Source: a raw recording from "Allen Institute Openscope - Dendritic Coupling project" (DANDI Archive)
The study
The authors image mouse visual cortex at two depths at once, one aimed at distal apical dendrites and one at cell bodies, to ask whether dendrite-soma coupling depends on how well visual input matches predictions.

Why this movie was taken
It is one of many sessions with habituated image sequences and occasional violations; this excerpt was not chosen for its content. Awake head-fixed female mouse 641331 (Rbp4-Cre;Camk2a-tTA;Ai93, 166 days), free to run, posteromedial visual area. Layer 5 pyramidal neurons express GCaMP6f (brighter when calcium rises with activity). Left: nominal depth 21 µm, dendrite plane; right: 370 µm, cell-body plane. Contrast is fixed separately per panel; bright cells can ghost at the same spot in the other panel. 135 frames, 0 to 39.56 s, about 0.3 s each (two raw frames averaged, then smoothed and a 3-frame running mean, so single 0.3 s images are not resolved). Motion-corrected by the authors; scale not recorded. Gabor sequences ('fixed' block) run throughout, repeating every 1.5 s; surprise sequences at 7.9-10.6 and 27.4-30.1 s. Running (2 s means, cm/s): 31-70 in 0-10 s, 1-9 in 10-14 s, 64 in 14-16 s, 2 in 16-18 s, 50-80 in 18-26 s, then 1-54.

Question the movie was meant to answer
Does activity in either plane change with regular or surprise sequences, or with running, and do the planes vary together?

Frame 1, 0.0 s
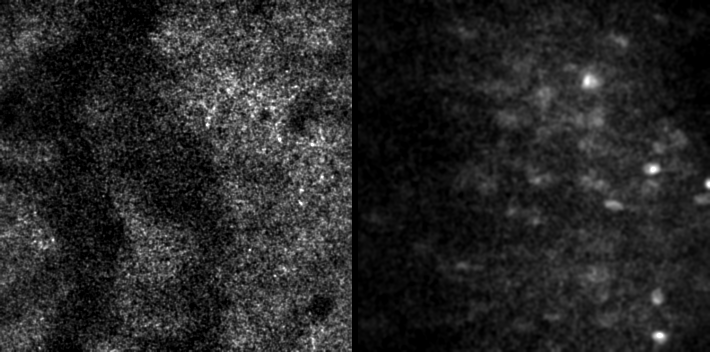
Layer 5 pyramidal neurons, the cortex's main output cells, are being sampled at both ends. Their somata lie in the deep plane, and each sends an apical dendrite up to a tuft just beneath the pia. In other work, basal and perisomatic inputs carry much of the feedforward drive, while the tuft receives long-range feedback; tuft calcium spikes can push the soma into bursts, and somatic spikes can travel back up. If feedback carries predictions, surprise sequences might change how tuft and soma relate. GCaMP6f reports calcium rather than voltage, and running may raise activity by itself through arousal and motor inputs.

The mouse is now running fast during regular Gabor sequences. In the cell-body plane, a handful of compact somata stand out above many dim ones, which fits sparse firing, though strong indicator expression or high resting calcium could look the same in one frame. The superficial plane holds a fine mesh of labelled processes with scattered bright points, probably tuft branches cut in cross-section, though noise limits tracing them. Broad dark bands crossing it are probably surface vessels, which exclude labelled processes and absorb light. Nothing here links a given tuft branch to a given soma.

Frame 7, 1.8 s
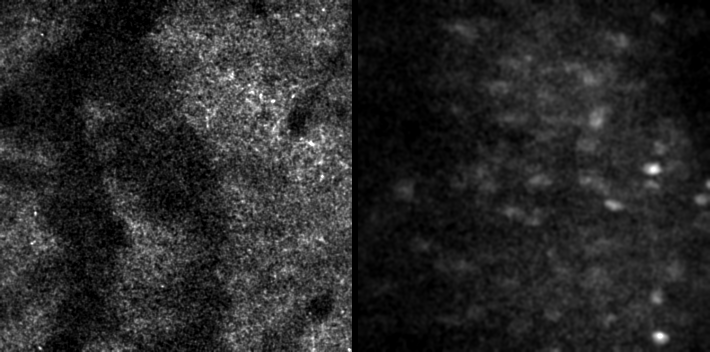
Individual layer 5 neurons are changing their calcium separately while the mouse keeps running and regular sequences continue. One of the brightest somata at the start loses over half of its extra signal by about 0.6 s and nears baseline by 1.8-2.1 s, and a soma just below it brightens gradually from about 1.2 s. The fall fits GCaMP6f decaying after a burst, so that cell's initial brightness was mostly activity rather than heavy expression. Several other bright somata hold steady; they may be firing steadily or simply be rich in indicator.

In the tuft plane, short thin segments beside a vessel stand out at different times: one oblique run near 0.6-0.9 s, then a small forked branch by 1.5-1.8 s. These are probably local or branch-wide calcium signals, because the surrounding mesh stays in register while they come and go; a small axial movement cannot be fully excluded. The diffuse signal between cells climbs by about 5% in both planes together from 0.9 to 1.8 s, although the bright somata share no rise. Neuropil calcium could do this, but so could light leaking between planes or a common change in collection.

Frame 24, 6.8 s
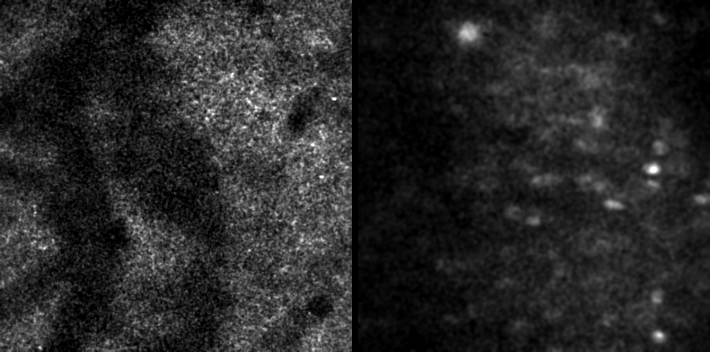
Layer 5 neurons take turns being active while running and regular sequences continue. A large, isolated soma peaks near 2.4 s, then a compact one nearby is bright at 3.5 s and gone by 5.0 s. At one end of the group, a soma flares at 4.7-5.0 s as its bright neighbour dims, and that neighbour recovers by 6.8 s, when a previously faint soma lights up strongly. The soma just above the steadily bright one also brightens briefly at 5.0-5.6 s, in the middle of the run. Such staggered transients fit short bursts followed by GCaMP decay. Tissue movement is an unlikely cause, because neighbours change in opposite directions while the steadiest somata hold their place and signal. The bright cells do not visibly repeat at each 1.5 s sequence, and sustained running does not lift the whole population together.

In the tuft plane, the forked branch beside the vessel stays distinct to about 4.1 s, then weakens. Two nearby points persist as it fades and the mesh around it keeps its pattern, which favours branch calcium. No clear set of tuft branches accompanies the somatic events. This is all before the first surprise, so it serves as a baseline.

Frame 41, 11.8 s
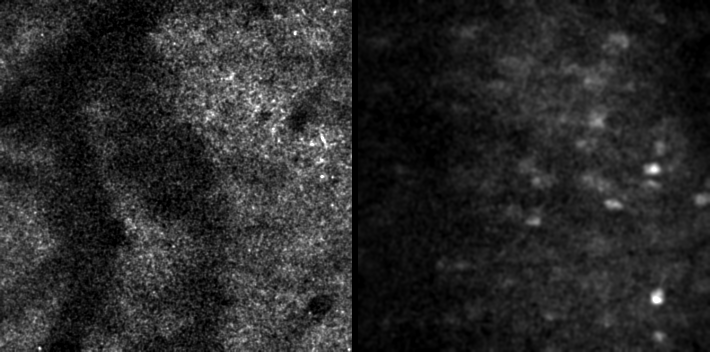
Layer 5 neurons fire in small clusters around the first surprise sequence, and a tuft branch and a soma now rise as a pair. The isolated soma that flared at 6.8 s is decaying at 7.7 s, when four others are bright, two of them strongly. Their rise is under way by 7.4 s, before surprise onset at 7.9 s, so surprise did not start it. A thin forked tuft branch lights over the same period, 7.4-8.3 s.

About 1 s after surprise onset, a thick tuft segment beside the small vessel brightens from 9.2 to 9.7 s. A large pale soma beside the steadily bright one follows about 0.3 s later, peaks at 9.7 s and fades by 10.3 s. They lie at different positions, so bleed-through cannot link them. A soma and its own tuft would behave this way; in V1, almost all layer 5 tuft events also appear in the soma [PMC6974354]. Two cells sharing input would fit too, and thin branches can report calcium sooner than somata, so the order does not show where the event began. One event during a surprise does not establish a surprise response, and the mouse is running fast until about 10 s.

Another isolated soma is active at 9.4-9.7 s, one at 10.0-10.9 s as a thin curved branch shows faintly, and a different one at 11.8 s, after regular sequences resume.

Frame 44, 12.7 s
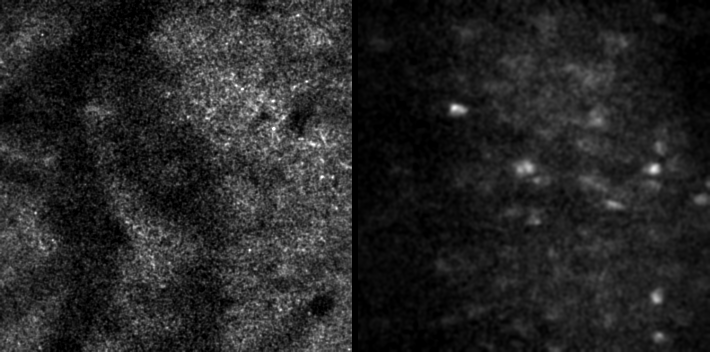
Two layer 5 sites become active about 2 s after the first surprise sequence ends, while regular sequences run and the mouse moves slowly. A two-lobed site, briefly raised near 10.9 s and faint again at 11.8 s, strengthens through 12.7 s; it is probably two neighbouring somata or one with a dark, GCaMP-poor nucleus. An isolated soma, already active once near 9.7 s, emerges at 12.1 s and rises steeply to 12.7 s, as expected from a burst or several added spikes. The soma that was brightest at 11.8 s decays. These neurons clearly do not need fast running to be active, but this delay gives no case for a surprise response, and slowing or chance would fit as well.

In the tuft plane, faint patches strengthen at the positions matching both rising somata, one within a vessel's shadow, so optical bleed-through is likelier than dendrite-soma coupling. Separately, the oblique segment beside the small vessel weakens as an adjoining one becomes clearer by 12.7 s, which could be branch calcium.

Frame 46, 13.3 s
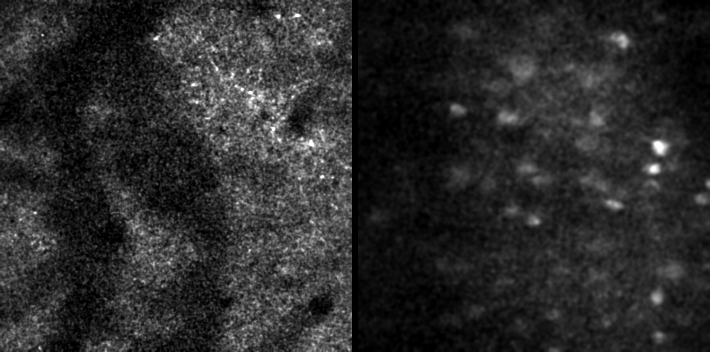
Several layer 5 neurons now become active nearly together, with a tuft-plane rise alongside, the clearest shared change so far. The soma above the steadily bright one climbs slightly by 13.0 s and sharply by 13.3 s, while a ring-like soma near the group's outer edge, an elongated one and a large diffuse one also brighten. The two sites active at 12.7 s decay, so the bright cells are a changed subset rather than everything brightening alike. The diffuse signal between them does rise in both planes together, by about a tenth or more, which could be neuropil calcium or leakage between planes.

In the tuft plane, an oblique beaded chain and a stack of short segments emerge near the small vessel, with no matching bright somata, so bleed-through is unlikely. The earlier patch matching the isolated soma weakens with it, supporting bleed-through there. Tuft calcium from feedback or backpropagating spikes is plausible. Brain movement is a weaker explanation, because the mesh around these branches and the steady somata keep their positions.

Regular sequences continue, 2.7 s after the surprise, so a surprise response is doubtful. Fast running is recorded from the 14 s bin; its onset or preceding arousal may contribute.

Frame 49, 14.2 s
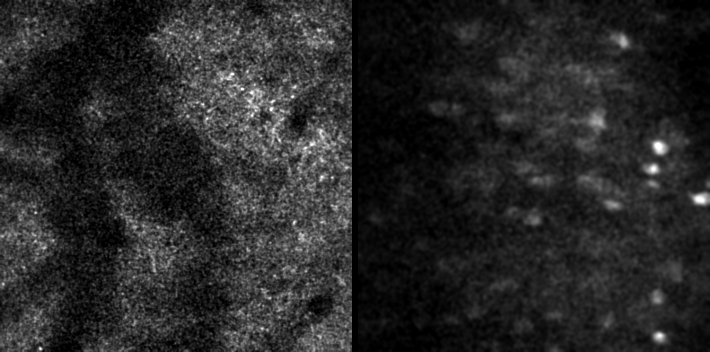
The layer 5 population hands activity to another subset around the return to running, rather than rising as a whole. A soma at the group's outer edge strengthens steadily from 13.3 s to become one of the brightest by 14.2 s, and a lone soma far from it rises over the same period. Sustained spiking would add GCaMP6f signal this way. The brightest soma stays high until 13.9 s and then falls, while the large diffuse one and two smaller ones fade. Both rises begin before the 14 s running bin, so arousal or run onset could contribute, but the regular sequences offer no special trigger.

In the tuft plane, the oblique chain breaks up, while short segments appear across the small vessel and a thin process emerges in an island of tissue between large vessels by 13.9 s. Different branches gaining and losing calcium would explain this swap; the surrounding mesh gives no sign that the plane has shifted. The patch matching the isolated soma has faded with that soma by 13.9-14.2 s, which strengthens the bleed-through reading. No tuft branch can be assigned to these somata.

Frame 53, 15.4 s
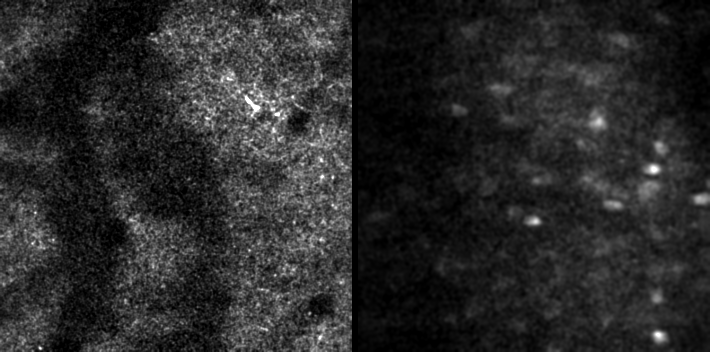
Layer 5 neurons keep swapping activity during fast running and regular sequences, while one tuft dendrite produces the strongest superficial signal so far, together with a soma. The soma above the steadily bright one and the outer-edge soma lose much of their signal by 14.8 s, then level off, as expected when GCaMP6f decays after a burst. A small soma away from them rises from 14.5 s and stays bright from 14.8 s. Running again gives no population-wide lift.

In the tuft plane, a thin process far from the small vessel brightens at 14.5-14.8 s and fades by 15.4 s. At 15.1-15.4 s the thick segment last lit at 9.2-9.7 s intensifies again, and the signal extends in line with it across the end of the vessel, so a long stretch of one dendrite is probably filling with calcium. The lit stretch also makes the dark vessel look rounder, so that outline need not mean movement. The large pale soma beside the steady one rises with it, lagging by about 0.2 s, as it did near 9.2-9.7 s. Their positions differ, so bleed-through is unlikely. A second paired event makes them candidates for one neuron, whether by a dendritic spike or a backpropagating burst, although two cells sharing input remain possible.

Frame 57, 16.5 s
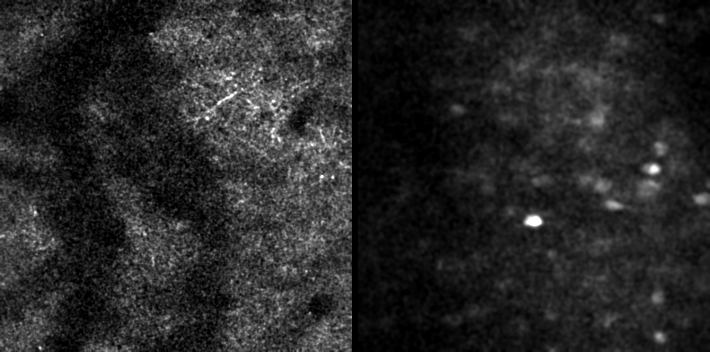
One layer 5 neuron fires a strong new burst as the mouse goes from fast running to near standstill. This isolated soma, already moderately bright, dips slightly at 15.6 s, climbs by 15.9 s and becomes the brightest cell at 16.2-16.5 s, probably from added spikes before GCaMP6f had decayed. Its peak is clipped, so a plateau cannot be judged. The large pale soma peaks at 15.9 s and then fades, while a lone soma far from it decays steadily. Activity again passes between cells.

In the tuft plane, the thick dendrite peaks at 15.6-15.9 s and is back near its resting level by 16.5 s, slightly ahead of the pale soma, which still keeps part of its signal. The thinner branch probably clears calcium faster, so the pair rises and falls almost as one. A thin oblique branch appears at 15.9 s and outlasts the thick dendrite to 16.5 s. Its later timing suggests another neuron, and it roughly matches the isolated soma's burst, but one coincidence does not link them. The vessel looks oblique again once the dendrite crossing its end has dimmed, so this outline change follows calcium in that dendrite and is poor evidence of brain movement.

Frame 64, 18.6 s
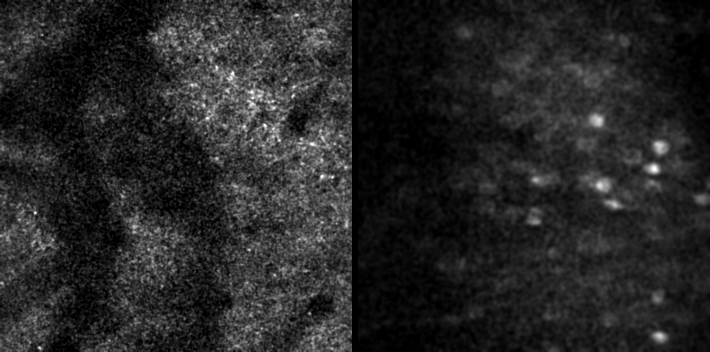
Several layer 5 neurons rise together as fast running resumes, after the strong burst in the isolated soma ends. That soma fades from about 17.1 s and is weak by 18.3 s, as GCaMP6f would after spiking stops. From 18.0 s the soma above the steadily bright one, a two-part central site and, slightly later, a round soma farther from it all strengthen through 18.6 s, while the large pale soma shrinks to a dim arc. The first also rose near 13.3 s, just before the previous run, but it rose at 5.0-5.6 s in mid-run as well, so recurring arousal or motor drive at run onset is only one possibility. Regular sequences continue, without a surprise to explain it.

In the tuft plane, the oblique branch is lost by 17.1 s. A cluster of points and short segments strengthens beside the small vessel from 18.0 s, partly where the beaded chain lay at 13.3 s. Shared drive to these branches and the somata is possible. The diffuse signal does not join in: it drops slightly in both planes from 18.0 to 18.6 s, so this is a rise of particular cells and branches rather than of the whole tissue.

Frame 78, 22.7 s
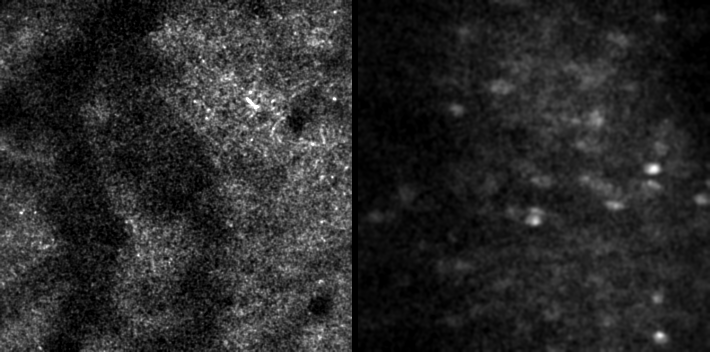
The layer 5 neurons that rose together around run onset do not stay active, although fast running and regular sequences continue. The two-part central site and the soma above the steadily bright one lose much of their signal by 19.2 s, and the round soma follows by 20.1 s, as GCaMP6f would after brief bursts. Sustained drive by running therefore does not explain them; a transient signal at run onset or chance overlap could. The diffuse signal is also low in both planes at about 19-21.5 s, despite the fastest running. Staggered activity resumes: a cell just below the round soma and a lone distant one near 20.1-20.7 s, and a neighbour of the elongated soma near 20.7-21.3 s. The isolated soma that burst at 16.5 s strengthens again through 22.7 s, with a second spot just beside it.

In the tuft plane, the same thick dendrite that lit at 9.2-9.7 and 15.1-15.9 s brightens for a third time at 22.4-22.7 s, with curved processes near the small vessel. The large pale soma is just beginning to rise at 22.7 s, again slightly after it. This recurrence at one fixed place favours calcium in that dendrite over brain movement exposing a different branch.

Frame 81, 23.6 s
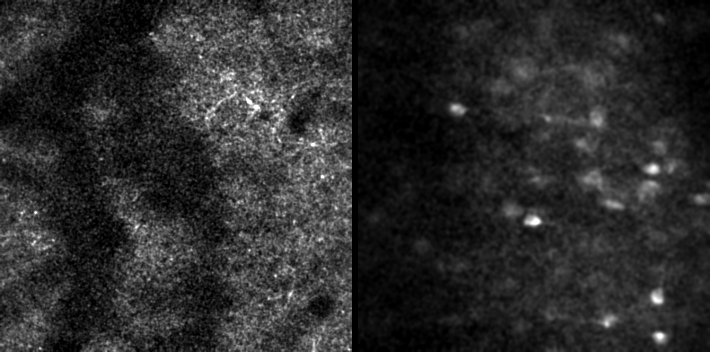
Several layer 5 neurons rise close together in the middle of the fast run, so such clustering is not limited to run onsets. A soma set apart from the group climbs by 23.0-23.3 s, and one near the steadily bright distant soma jumps at 23.3 s. By 23.6 s a previously faint neighbour has emerged too. The isolated soma of 16.5 s dips at 23.0 s and then brightens strongly while the spot beside it fades, so these are probably two cells. The diffuse signal rises in both planes together as well. Regular sequences continue, with no surprise to explain this.

The thick tuft dendrite stays bright to 23.3 s and the large pale soma peaks at 23.3 s, about 0.3 s behind it. This third paired event strengthens the case for one neuron or tightly shared input. As the thick dendrite fades, the thin curved branch that followed it at 15.9-16.5 s joins it again by 23.6 s, so their order also repeats. A fine branched process emerges near the second vessel as the newly active faint soma rises, a single coincidence.

Thin processes, probably proximal dendrites, also appear beside several somata, as spikes invading them would produce. Brain movement is an unlikely common cause, because the fine pattern of both planes keeps its alignment.

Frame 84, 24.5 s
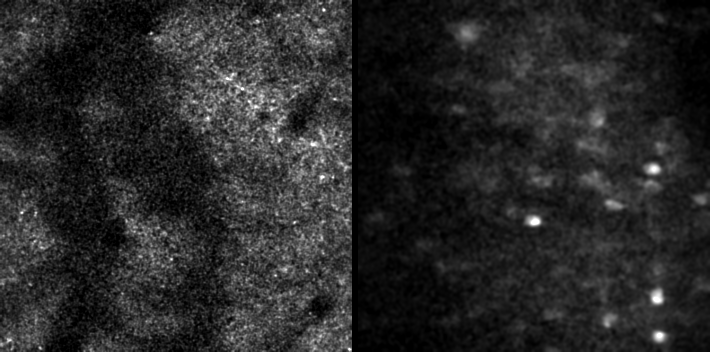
Only part of the layer 5 cluster at 23.6 s quiets within a second, although fast running and regular sequences continue. The soma set apart from the group loses most of its signal by 24.2 s and is barely visible by 24.5 s, while the pale cell beside the very bright central soma and the large pale soma also fade, as GCaMP6f would after brief bursts. The very bright central soma and the distant one that jumped at 23.3 s stay high to 24.5 s, so their firing probably lasted longer. Another isolated, diffuse soma, faint at 24.2 s, emerges clearly by 24.5 s.

The thin processes beside the somata weaken too, one while its adjacent soma persists. In other work, calcium often clears faster from thin dendrites than from cell bodies.

In the tuft plane, the thick dendrite goes first, by 23.9 s, ahead of its paired pale soma; the curved branch lasts to 24.2 s, and a straighter oblique chain is clear by 24.5 s. Dendrites ending their calcium signals at different times explain this order, which repeats that of 15.4-16.5 s for the first two. The pale soma and thick dendrite again end almost together, allowing for slower somatic decay.

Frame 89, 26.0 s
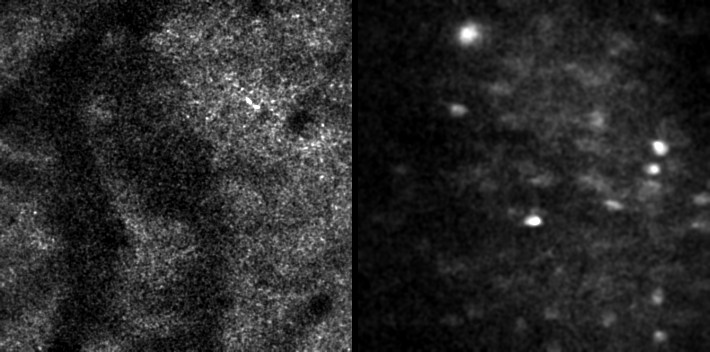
One isolated layer 5 neuron fires a strong burst and others follow in turn, still within regular sequences before the second surprise and mostly during fast running. The diffuse soma that emerged at 24.5 s climbs steeply and clips by 25.1 s, so added spiking is likely; it eases only by 26.0 s. The soma above the steadily bright one strengthens from 24.8 s to a peak near 26.0 s, while a soma near the first emerges at 25.7 s. Two distant bright somata decay meanwhile. Because the soma above the steady one rises here well into a run, as it did at 5.0-5.6 s, its rises at 13.3 and 18.0 s are weak evidence for a run-onset signal.

In the tuft plane, faint patches appear in the vessel shadow at the positions of two rising somata, most simply bleed-through. The thick dendrite is different: it lights again at 25.7 s and intensifies by 26.0 s, and the large pale soma begins a smaller rise about 0.3 s later. This is the fourth time the two have risen in the same order, which makes a shared neuron, or at least shared input, more likely than chance. Faint signal again fills the dendrite where it crosses the small vessel, making the vessel look compact without requiring movement.

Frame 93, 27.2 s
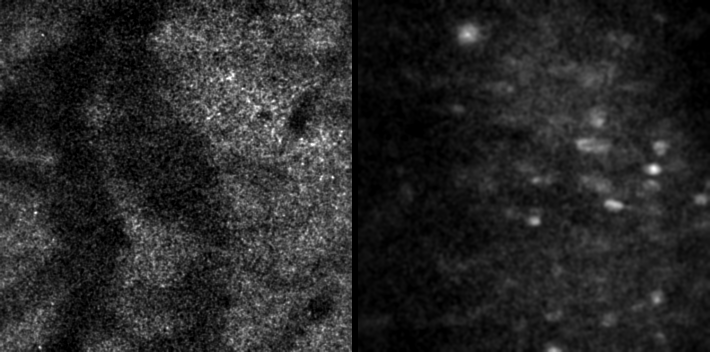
Several layer 5 neurons quiet together just before the second surprise sequence, while a smaller set becomes active. The soma above the steadily bright one stays clipped to 26.3 s, then falls quickly to a dim shape with a darker centre, probably its GCaMP-poor nucleus. The very bright central soma and both isolated ones also decay, as expected when bursts end. A wide, pale site, perhaps two adjoining cells, emerges at 26.6 s and strengthens through 27.2 s, and another soma appears far from it from 26.9 s. Both rises begin before surprise onset at 27.4 s, so they belong to the baseline. The steady soma loses only about a tenth of its signal, far less than the decaying cells, so those falls are mostly activity.

In the tuft plane, the thick dendrite fades by 26.9 s, and the large pale soma, which peaked at 26.3 s, is declining by 27.2 s. The pair therefore ends its fourth event together. The small vessel looks oblique again once the dendrite crossing it dims, and the small dark spot beside the segment is a lasting feature that a lit dendrite merely outshines. Neither supports brain movement as the cause.

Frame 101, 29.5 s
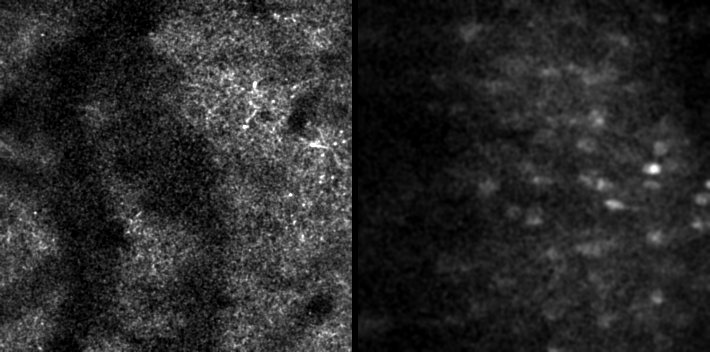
Tuft branches light up in two successive sets during the second surprise sequence, while most layer 5 somata grow quieter. About 0.6 s after onset, a thin process beside the small vessel becomes a short, bright segment; with another oblique branch and a process across the vessel, it peaks around 28.3-28.6 s and mostly fades by 29.2 s. These three rise and fall together, as branches of one neuron would, and none of the somata in view clearly matches them. A forked, beaded process and a thick segment on the vessel's far side then strengthen by 29.5 s.

The fine pattern elsewhere in the plane stays aligned through both sets, which favours branch calcium over movement. No soma rises at matching positions, so bleed-through is unlikely. A soma lying elsewhere begins to rise at 29.2-29.5 s alongside the second set and could be its partner, but this is a single coincidence.

The isolated soma and the wide site decay, consistent with earlier bursts ending. A central soma peaks briefly near 28.9 s. Feedback to the tuft during surprise is possible, but other tuft branches lit just as clearly during regular sequences, running is changing too, and parent somata may be unsampled.

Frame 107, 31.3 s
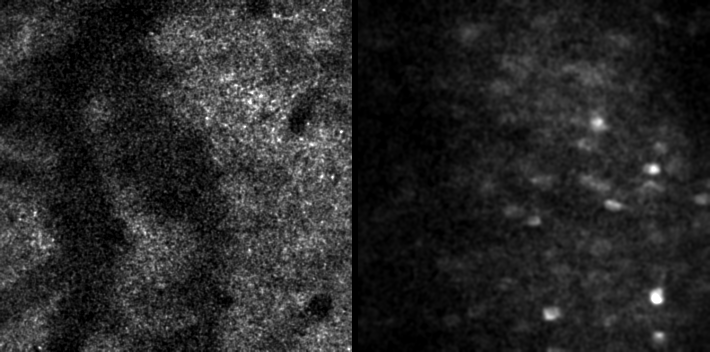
Layer 5 activity shifts to a new set of somata as the second surprise sequence ends, and the recurring tuft dendrite rises with its pale soma for a fifth time. The thick oblique dendrite brightens from 30.1 s, the large pale soma follows within about 0.3 s, both are high at 30.4-31.0 s, and both are falling by 31.3 s. The same pair rose near 9.2, 15.2, 22.7 and 25.7 s, so it is not specific to surprise. One neuron seen at both depths is the simplest reading, although shared input to separate cells would also fit.

Other branches do not follow it. The forked, beaded process fades by 30.4 s, and the far-side segment weakens by 30.7 s. The soma that rose with them peaks at 30.1 s and then decays, so these may be another pair seen only once.

Three somata lying apart from the main group strengthen from about 30.1-30.4 s. One of them jumps at 31.0 s and clips by 31.3 s, which fits a strong burst, with no visible tuft counterpart except a patch at its own position. A central soma climbs from 30.7 s. The steady soma holds, arguing against a plane-wide focus change. These rises could be late surprise responses, but regular sequences, changing running and chance fit equally.

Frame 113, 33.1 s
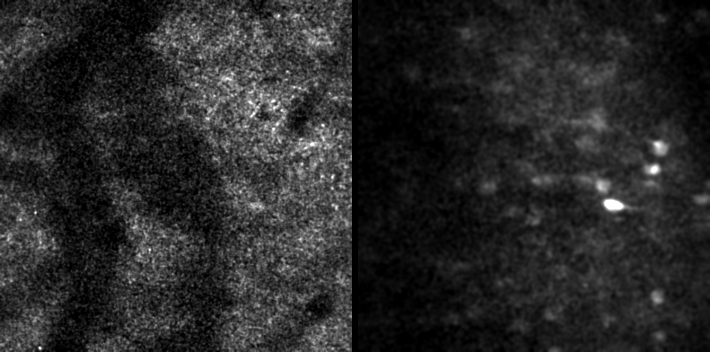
Layer 5 activity passes from the outlying somata to the central group, about 2-3 s after the second surprise and during regular sequences. The three outlying somata fade; the strongest stays clipped to 31.6 s, then declines to a dim spot by 33.1 s, as GCaMP6f would after a burst. A round soma peaks near 32.2 s, and a compact one emerges beside the elongated soma. The elongated soma itself rises at 32.5 s and clips at 32.8-33.1 s, probably from a burst, while the thin process at its end, faint earlier, becomes clearer. This is probably a proximal dendrite filling with calcium. The soma above the steady one then jumps at 33.1 s. The long delay gives little support for a surprise response.

In the tuft plane, a new patch appears at the elongated soma's matching position as it bursts, so bleed-through is likelier than coupling. Branches near the small vessel change only weakly and separately from it. The thick dendrite and its pale soma both stay low, so other somata can burst strongly without engaging that pair.

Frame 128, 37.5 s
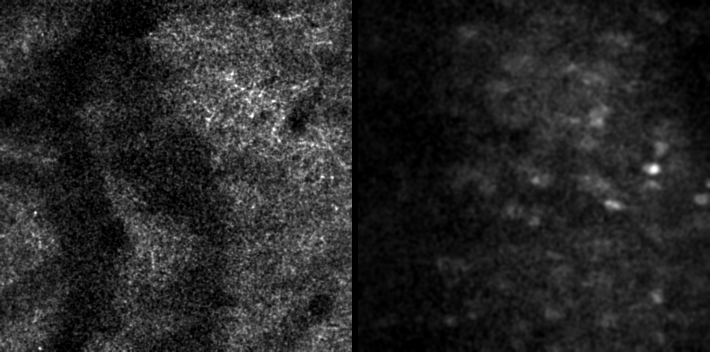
Layer 5 output winds down through a last few staggered bursts during regular sequences, while more tuft branches become visible. The soma above the steady one peaks, clipped, near 33.7 s and falls sharply by 34.5 s, when a pale neighbour is briefly active. The elongated soma declines too, but stays moderately bright to 36.6 s, so some continued spiking may slow its GCaMP6f decay. A central soma peaks around 35.4 s, and the compact cell beside the elongated one recovers by 36.6 s. By 37.5 s these are dim, yet the steady soma holds, arguing against plane-wide focus loss.

In the tuft plane, the patch matching the elongated soma fades with it, supporting bleed-through. A beaded, branching network strengthens near the small vessel by 36.6-37.5 s, with other processes appearing farther away. Shared tuft input or backpropagating spikes could raise calcium in these branches; the aligned mesh around them gives no sign of axial movement. The diffuse signal rises in both planes together to about 36.3 s and is falling in both by 37.2 s. The planes therefore do not diverge, although neuropil calcium and leakage between planes cannot be separated here.

